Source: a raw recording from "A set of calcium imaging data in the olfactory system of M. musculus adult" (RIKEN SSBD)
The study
In vivo two-photon GCaMP imaging at several stages of the adult mouse olfactory system, made to compare activity during nasal airflow (natural breathing, artificial sniffing or continuous flow) and during odors at several dilutions.

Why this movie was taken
It is one trial of many, not chosen for what it shows, and may be uneventful. It films mitral/tufted cells of the olfactory bulb (dendrites in glomeruli, inferred) in a living mouse. GCaMP (variant not recorded) brightens when calcium rises. Odor 'Hex' (hexanoic acid or hexanal) 1:100 and continuous airflow in place of sniff pulses are inferred from file labels; the odor itself may be pulsed. Stimulus times are not recorded; onset near 54 s is inferred from other sampled trials of the series. Both panels show the same 509 x 24 µm strip, 0.66 µm per pixel, enlarged 3x. Top: fluorescence (gray), lightly smoothed. Bottom: dF/F against the mean of 47-52 s, blurred 4 µm: black no change, red +30%, yellow +80%, white +150% or more, blue -25%, cyan -50%. 207 frames, 0.106 s apart, each the mean of 3 scans, cover 47.0-68.8 s of 76 s. No motion or bleaching correction, so movement or focus shifts can also change the colors.

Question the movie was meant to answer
Does fluorescence in this strip change around the inferred odor time under continuous airflow, and if so where, when and in which direction?

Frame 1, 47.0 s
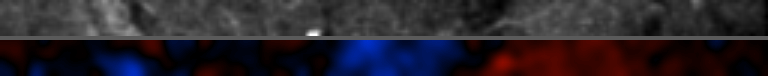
The strip probably crosses several glomeruli of the olfactory bulb, where axons of sensory neurons expressing one receptor type excite the dendritic tufts of mitral and tufted cells. Spikes and synaptic input let calcium into these dendrites and brighten GCaMP, while periglomerular and short-axon cells restrain them, so a glomerulus can be excited or suppressed. Breathing normally drives this input in pulses, partly because sensory neurons also sense airflow mechanically. Continuous airflow should remove much of that rhythm, and the trial asks how the dendrites then respond to hexanoic acid or hexanal, inferred to arrive near 54 s.

Now, about 7 s before that, the dendrites are already unevenly active. A stretch of neuropil roughly 90 µm long is below its own 47-52 s mean, while a neighbouring stretch of about 100 µm, beyond a darker gap that may be a vessel or glomerular border, is modestly above it. Both are about glomerulus-sized, so they probably reflect separate spontaneous or airflow-driven fluctuations, though tissue movement could contribute. Because this frame belongs to the reference period, neither is an odor response. The small intense spot beside the low stretch may be a cell body, but its identity is uncertain.

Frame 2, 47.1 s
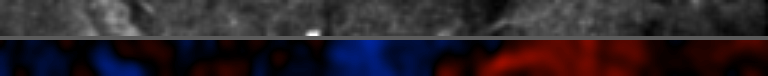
The dendrites hold almost the same pattern of activity over this tenth of a second. One glomerulus-sized stretch stays below its own 47-52 s mean and its neighbour across the dark gap stays modestly above. That persistence argues against single-frame noise, and suits calcium and GCaMP signals, which typically outlast the spikes and synaptic input that drive them by tenths of a second or more.

The only hint of change is where the two stretches meet. The low neuropil weakens toward its mean on the side facing the gap, and a small patch there is now just above it, while the raised stretch is slightly stronger. This could be dendrites there beginning to recover, but a small structure at the same edge also looks brighter in the raw fluorescence, so a slight tissue shift is equally possible. One frame cannot separate the two, and this is still baseline, well before the inferred odor.

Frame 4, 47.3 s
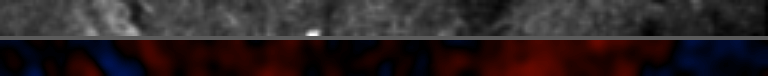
The glomerulus-sized stretch that began below its 47-52 s mean has now recovered, passing through a weaker deficit on the way and reaching its mean within about 0.2 s. Because the whole stretch recovered, and not just the edge facing the dark gap, returning dendritic calcium is now more likely than a small local shift. Renewed sensory input or fading inhibition from periglomerular and short-axon cells could do this, and GCaMP can rise this fast.

The neighbour across the gap stays modestly above its mean but is weaker. Neuropil on the other side of the bright spot has risen slightly, over roughly 100 µm, while the far end of the strip has slipped slightly below its mean. These regions do not rise and fall together, so one uniform brightness change cannot explain them, though uneven focus drift could. The paired low and high bands along the bright oblique structure look more like movement. All of this is spontaneous or airflow-related baseline, before the inferred odor.

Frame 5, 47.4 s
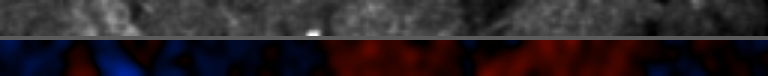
The glomerulus-sized stretch that had just recovered keeps climbing, and its dendrites now sit about 6% above their 47-52 s mean across nearly their full length up to the dark gap. The steady climb over about 0.4 s, from roughly 9% below to 6% above, fits a slow swing in mitral/tufted calcium. Rising sensory input, intraglomerular glutamate and fading inhibition could each drive it; the mean is only an average level, so crossing it does not say which. The neighbour across the gap stays about 7% raised, so the two are now high together, though they arrived there differently.

Neuropil on the other side of the small bright spot does the opposite, dipping from about 4% above its mean to 2% below within 0.1 s. A change that small and brief is close to ordinary frame-to-frame variation, so it may be flicker rather than activity. The low band along the oblique structure persists and deepens slightly, as expected if this bright, sharp-edged structure is displaced by a fraction of a micrometre. Such a displacement would hardly change a broad, even stretch of neuropil. This is still baseline, before the inferred odor.

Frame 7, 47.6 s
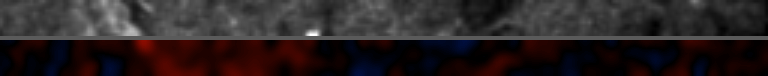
The glomerulus-sized stretch loses its excess over about 0.2 s and ends at its 47-52 s mean, while the neighbour across the dark gap fades to a patchy remnant. Neuropil on the other side of the small bright spot does the reverse, climbing from about 2% below its mean to 6% above it over roughly 100 µm, so the high and low regions have swapped across a border near that spot.

Such a border suits separate glomeruli with independent input, and lateral inhibition could in principle make them alternate, though one swap cannot show that. The swings are only 5-10%, so a brief fall in dendritic calcium could produce them without unusually fast GCaMP. The low band along the oblique structure largely disappears over the same interval, as expected if that bright-edged structure shifts back by a fraction of a micrometre. A sideways movement that small would barely alter whole stretches of neuropil, although a focus change is harder to exclude. This remains baseline, and it shows that glomeruli fluctuate by several percent before any odor.

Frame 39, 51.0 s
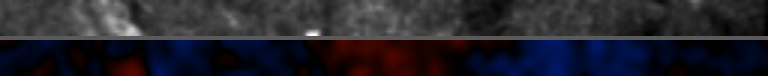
The dendrites keep fluctuating glomerulus by glomerulus without a steady rhythm, and the overall state has changed little in 3.4 s. The central glomerulus-sized stretch is about 8% above its 47-52 s mean at 48.1 s, 8% below it for much of 48.5-49.5 s, and then high at 50.2-50.5 s and again at 50.9 s with a return to its mean between. Neuropil beyond the small bright spot sometimes does the opposite, as in this last swing, but the two are only weakly related overall.

Each fluctuation fills one stretch and stops at its borders, which suits spontaneous or residual input to separate glomeruli. The tissue moves only about 0.1 µm, roughly 2.4 times a second and probably with breathing, and that movement does not follow these signals. The fine process at the dark gap tends to brighten with the stretch across the gap, so it probably belongs to that glomerulus rather than marking focus. In companion trials of this strip with artificial sniffs, the ends and center swing by 20-25% every 0.6 s before odor; no such rhythm stands out here, so continuous flow has largely removed the sniff-driven input.

The stretch across the gap ends about 6% below its mean. The inferred odor is still about 3 s away.

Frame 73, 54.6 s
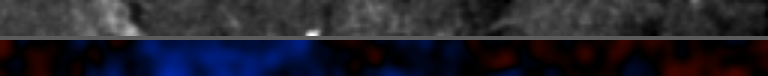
The dendrites show no clear odor response so far, about 0.6 s after the inferred onset. Mitral/tufted dendrites in a strongly driven glomerulus often brighten within a few hundred milliseconds, but no stretch here holds a rise. The odor may be late or weak, or its target glomeruli may lie outside the strip.

Neuropil between the oblique structure and the small bright spot is now about 9% below its 47-52 s mean over roughly 100 µm. This could pass for suppression by periglomerular or short-axon cells, but the same stretch was about 6% low at 54.0 s and near its mean at 54.2-54.4 s, so it fits the irregular baseline fluctuation better.

The other glomeruli also kept fluctuating independently. The central stretch was about 11% above its mean at 51.3 s and 12% below it at 52.1 and 53.7 s. The stretch across the gap rose about 12% at 53.1 s, while the central stretch was low, and about 6% at 54.0 s before returning to its mean. A lasting loss of drive at 51.0 s is therefore unlikely; its input, or the inhibition on it, probably just varies from moment to moment.

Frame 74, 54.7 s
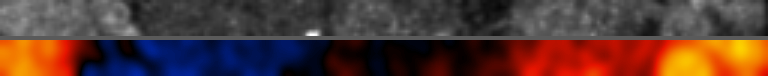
Dendrites at both ends of the strip are abruptly excited, probably the start of the odor response that was missing at 54.6 s. Within about 0.1 s, the roughly 50 µm stretch beyond the oblique structure climbs to about 50% above its 47-52 s mean. The stretch across the dark gap reaches about 25%, and the tissue past it about 55-60%, up to 70% in places. This far exceeds the earlier fluctuations. The raw fluorescence brightens too, while the small bright spot and dark gap barely move, so a focus shift is a poor explanation.

Such a fast, near-synchronous rise suggests a volley of sensory-axon glutamate, with spikes and synaptic input bringing calcium into mitral/tufted dendrites. An airflow change could also do this mechanically.

The central stretch is still at its mean, and the neuropil between the oblique structure and bright spot is about 9% below its own. Glomeruli are therefore not excited together, as expected if they differ in receptor type or latency. The neuropil's deficit predates the rise, so it is not evidence of lateral inhibition. Whether the central stretch is late or unrecruited, and whether the rise persists, remains to be seen.

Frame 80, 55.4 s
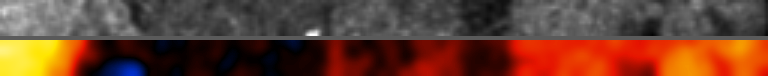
The odor response, if that is what this is, arrives as a pulse rather than a plateau, and a second pulse is now starting about 0.6 s after the first. At 54.8 s the central glomerulus-sized stretch joins in, so its dendrites were late rather than unrecruited. By 54.95 s they reach about 90% above their mean, while the far end beyond the oblique structure and the stretch across the gap reach about 120-125%, and the tissue past the gap about 75%. All then fall by more than half within 0.4 s. Sharp borders and unmoved structures argue against movement.

The extreme ends rise and fall first, with the gap and central stretches up to about 0.1 s behind. At 55.4 s both ends climb again while the middle is still fading. Onset latencies that differ between glomeruli are known from other work (PMC6397951). Pulsed odor is a likely pacemaker, since no 0.6 s rhythm stood out before; inhibition probably helps end each volley.

Neuropil between the oblique structure and bright spot shows only a small, late change, from about 9% below its mean before the volley to 8% above at 55.2 s, as the others fall, and back near its mean now. That is too little to call recruitment yet.

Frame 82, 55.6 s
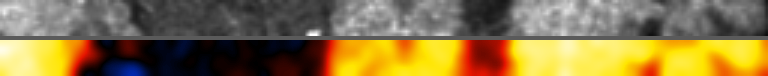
The second volley is now established, and the ends again lead. The tissue past the gap stretch levels off at about 80% above its mean and the far end at about 110%, while the gap stretch is still climbing, from roughly 35% to over 100% in 0.2 s. The central stretch climbs together with the gap stretch, from about 12% to 75%, so its slight lag in the first volley is not repeated. Leading ends and a trailing middle, now seen twice about 0.15 s apart, point to stable differences in sensory input strength or latency, probably set by receptor type, rather than chance fluctuation. Both volleys probably reflect rhythmic sensory-axon glutamate release. A pulsed stimulus is likelier than residual breathing, because the tissue's own movement is faster, at about 2.4 Hz.

Neuropil between the oblique structure and the bright spot stays near its mean, ending sharply at the central stretch. Its dendrites lack strong input at this moment, or inhibition cancels a weak one. The low patch beside the oblique structure barely changes through the volley, so it may be a small displacement rather than suppression. The dark gap's modest rise is probably light spilling from its bright neighbours and activity in the fine process that crosses it.

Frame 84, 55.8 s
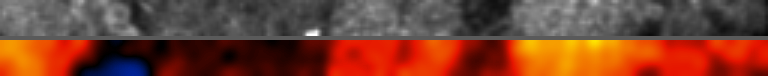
The second volley is now ending: the recruited glomeruli lose roughly half their excess within about 0.2 s. Sensory-axon glutamate release has probably paused, so dendrites clear calcium faster than it enters, while periglomerular and granule-cell inhibition may curb further spiking. The order resembles the first volley. Both ends have already dropped clearly at 55.7 s, when the gap stretch is still near 90%, and the gap and central stretches follow about 0.05 s behind, to about 55% and 33%. The far end is near 50% and the tissue past the gap near 30%, so all four stay above baseline.

Neuropil between the oblique structure and the bright spot drifts the other way, to about 7% above its mean. It made a similar small rise after the first volley, about 0.25 s behind the ends. A repeat at the same delay hints at weak, late excitation of these dendrites, though the rise is no larger than earlier baseline swings. The low patch beside the oblique structure persists as its neighbours dim, again suggesting displacement.

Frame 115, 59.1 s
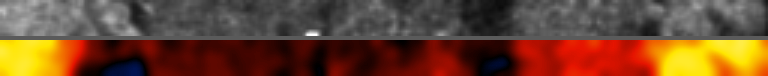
The recruited glomeruli are still firing in volleys more than 4 s after the first, about 0.6 s apart, so the input has neither stopped nor merged into a plateau. Both ends lead and fall first, with the gap and central stretches following together about 0.08 s later. The preserved order supports stable differences in input strength or latency.

The volleys weaken unevenly. The central stretch peaked at about 90, 75, 50 and then 40-43%, so most of its loss came in the first three or four volleys, and it returns to or slightly below its mean between them. The gap stretch peaks near 80%, down from about 125%, whereas the tissue past it still reaches about 80%, unchanged. Sensory adaptation, synaptic depression or inhibition could reduce input unevenly; bleaching should not spare one region.

Neuropil between the oblique structure and bright spot is slowly being recruited. Its peaks grow from about 8% after the first volleys to 13, 16 and 18%, the latest at 58.8 s, each about 0.25 s behind the ends. That stepwise growth at a fixed delay goes beyond its baseline fluctuation. In other experiments some glomeruli also receive glutamate that builds up over successive inhalations, including to hexanoic acid (PMC8059884).

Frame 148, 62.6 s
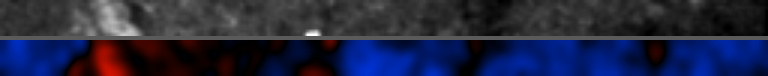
The volleys stop after a last peak near 60.4 s, and two groups of dendrites then part ways. The fast glomeruli fall below their pre-odor level by about 60.9 s and are lowest near 61.2-61.4 s, about 15-18% under their 47-52 s mean. Ongoing input under airflow had probably been partly tonic, so adapted sensory neurons, depressed synapses or lingering inhibition could leave less calcium than before. In other work, suppression of these cells usually comes with reduced glutamate input (PMC8059884).

The neuropil between the oblique structure and the small bright spot does the opposite. Its late pulses built up to about 25% at 59.5 s, merged, and reached about 28% at 60.8-61.2 s, while its neighbours were already low. It returned to its mean only by 62.6 s. This is a slow response that outlasts the volleys; the neuropil's texture stays in place, so sideways displacement cannot explain it.

The oblique structure, which contains round, cell-like profiles, also brightened by about 30% at 61.3 s and is now about 10% above its mean. Cells there may be active late, but a shift of about half a micrometre contributes at its edges. The central stretch has resumed small fluctuations, from about 7% above its mean at 62.3 s to 12% below now. The ends and gap stretch remain about 12% low.

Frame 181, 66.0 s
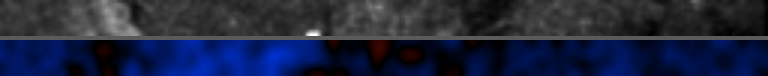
The dendrites remain without volleys, and most of the strip now sits modestly below its 47-52 s mean. The two ends and the gap stretch are roughly 6-10% low, shallower than the 11-13% at 62.6 s, as expected if sensory adaptation, synaptic depression or inhibition were slowly wearing off.

The neuropil between the oblique structure and bright spot, which responded late, has gone from its mean to about 13% below it, apart from a single brief rise of about 11% at 64.0 s. It may be undershooting after its own slow response, as the fast glomeruli did earlier. Slow bleaching or focus drift could add to these deficits, so their full size should not be read as suppression.

The central stretch fluctuates between about 4% above its mean and 11% below, much like baseline and without a fixed rhythm. The oblique structure has faded back to about its mean, which fits the end of late activity as well as tissue settling back toward its earlier position.

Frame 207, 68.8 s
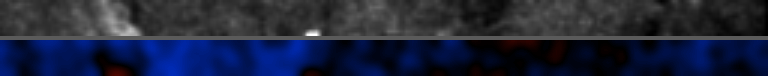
The glomeruli recruited by the presumed odor have settled back into baseline-like fluctuation, with no return of the volleys. The central stretch rises about 8% at 66.6 s and only about 5% at 68.4 s, while the gap stretch is slightly low. At 68.7 s the gap stretch rises about 6%, then returns near its mean by 68.8 s. These swings are as small as before the odor and stay within single stretches. During the volleys the two stretches rose together, so this is not a weak volley but probably the return of independent spontaneous input.

The gap and central stretches now average near their means, so their undershoot has mostly faded. The far end beyond the oblique structure, the tissue past the gap and the late-responding neuropil remain about 4-8% low on average, the neuropil reaching 12% at the end, so bleaching or uneven drift still complicates any claim of suppression.

Overall, the fast glomeruli show selective, rhythmic excitation from about 54.7 s until about 60.9 s, and one neuropil stretch responds more slowly, peaking near 61 s and gone by 62.6 s. Odor is the likeliest cause, but the missing stimulus record leaves an airflow change possible.

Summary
In the olfactory bulb, sensory axons excite mitral/tufted dendrites within glomeruli, local interneurons restrain them, and GCaMP reports the resulting calcium. From 47.0 to 54.6 s, glomerulus-sized stretches fluctuated irregularly and mostly independently by about 10%, probably from spontaneous input. Tissue movement, about 0.1 µm at 2.4 Hz, did not follow these signals.

At 54.7 s, both ends and the gap stretch were abruptly excited, and the central stretch followed at 54.8 s. By 54.95 s, mean excesses reached about 75-125%. Ten volleys followed, 0.6 s apart, the last peaking near 60.4 s. They suggest rhythmic sensory glutamate release, with calcium clearance and probably inhibition between them.

Neuropil between the oblique structure and bright spot responded differently. Its small pulses lagged the ends by about 0.25 s, grew over successive volleys and reached about 28% at 60.8-61.2 s, while the fast glomeruli had already fallen 15-18% below their means. It returned to its mean by 62.6 s. By 68.8 s baseline-like fluctuation had returned, with uneven deficits of about 4-12%.

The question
Yes. Both ends, the gap stretch and the central stretch brighten from 54.7-54.8 s, about 0.7 s after the inferred odor time, and pulse until about 60.9 s (frames 54.6-55.0, 55.4-55.8 and 59.1 s, plus the kymograph, which crosses a round, cell-like body beside the gap stretch). The neuropil between the oblique structure and the small bright spot brightens more slowly, from about 57 to 62.5 s. The fast glomeruli then dip below their means (about 61-66 s); this dip is largest just after the volleys, but drift or bleaching may add to what remains. A repeat trial of the same strip shows the same pattern. Timing, place and direction are clear. The cause is less so: stimulus times are unrecorded and no odor-free trial was compared. Odor is favoured because, in companion trials with artificial sniffs, the gap stretch barely follows the sniffs before odor (about 10%) yet exceeds 130% during it.

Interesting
1. Volleys under supposedly continuous airflow keep the same 0.6 s period as the artificial sniffs of companion trials, although no such rhythm stands out before onset. Breathing is an unlikely pacemaker, since tissue movement runs at 2.4 Hz. The apparatus probably pulses the odor, or the flow that carries it. The rhythm is certain; its source is inferred. Record respiration, nasal flow and odor concentration together, then vary the pulse rate.

2. Glomeruli keep an order across all ten volleys: the ends lead, the gap and central stretches follow together about 0.08 s later, and the late neuropil trails by about 0.25 s. Glomerulus-specific latencies are known (PMC6397951), and receptor sensitivity or local inhibition could set them. I am confident in the order, less so in the mechanism. Use faster imaging across concentrations, with sensory-axon imaging and inhibitory blockade.

3. The same stimulus adapts one glomerulus and builds up another. Central peaks fall from 90 to about 40%, the tissue past the gap holds near 80%, and the late neuropil grows and outlasts the volleys. Glutamate input to mitral/tufted dendrites can adapt or facilitate in this way, differing between glomeruli (PMC8059884), but interneurons could contribute. I am confident in the difference because a repeat trial shows it too. Image sensory terminals, glutamate and dendrites in the same glomeruli.

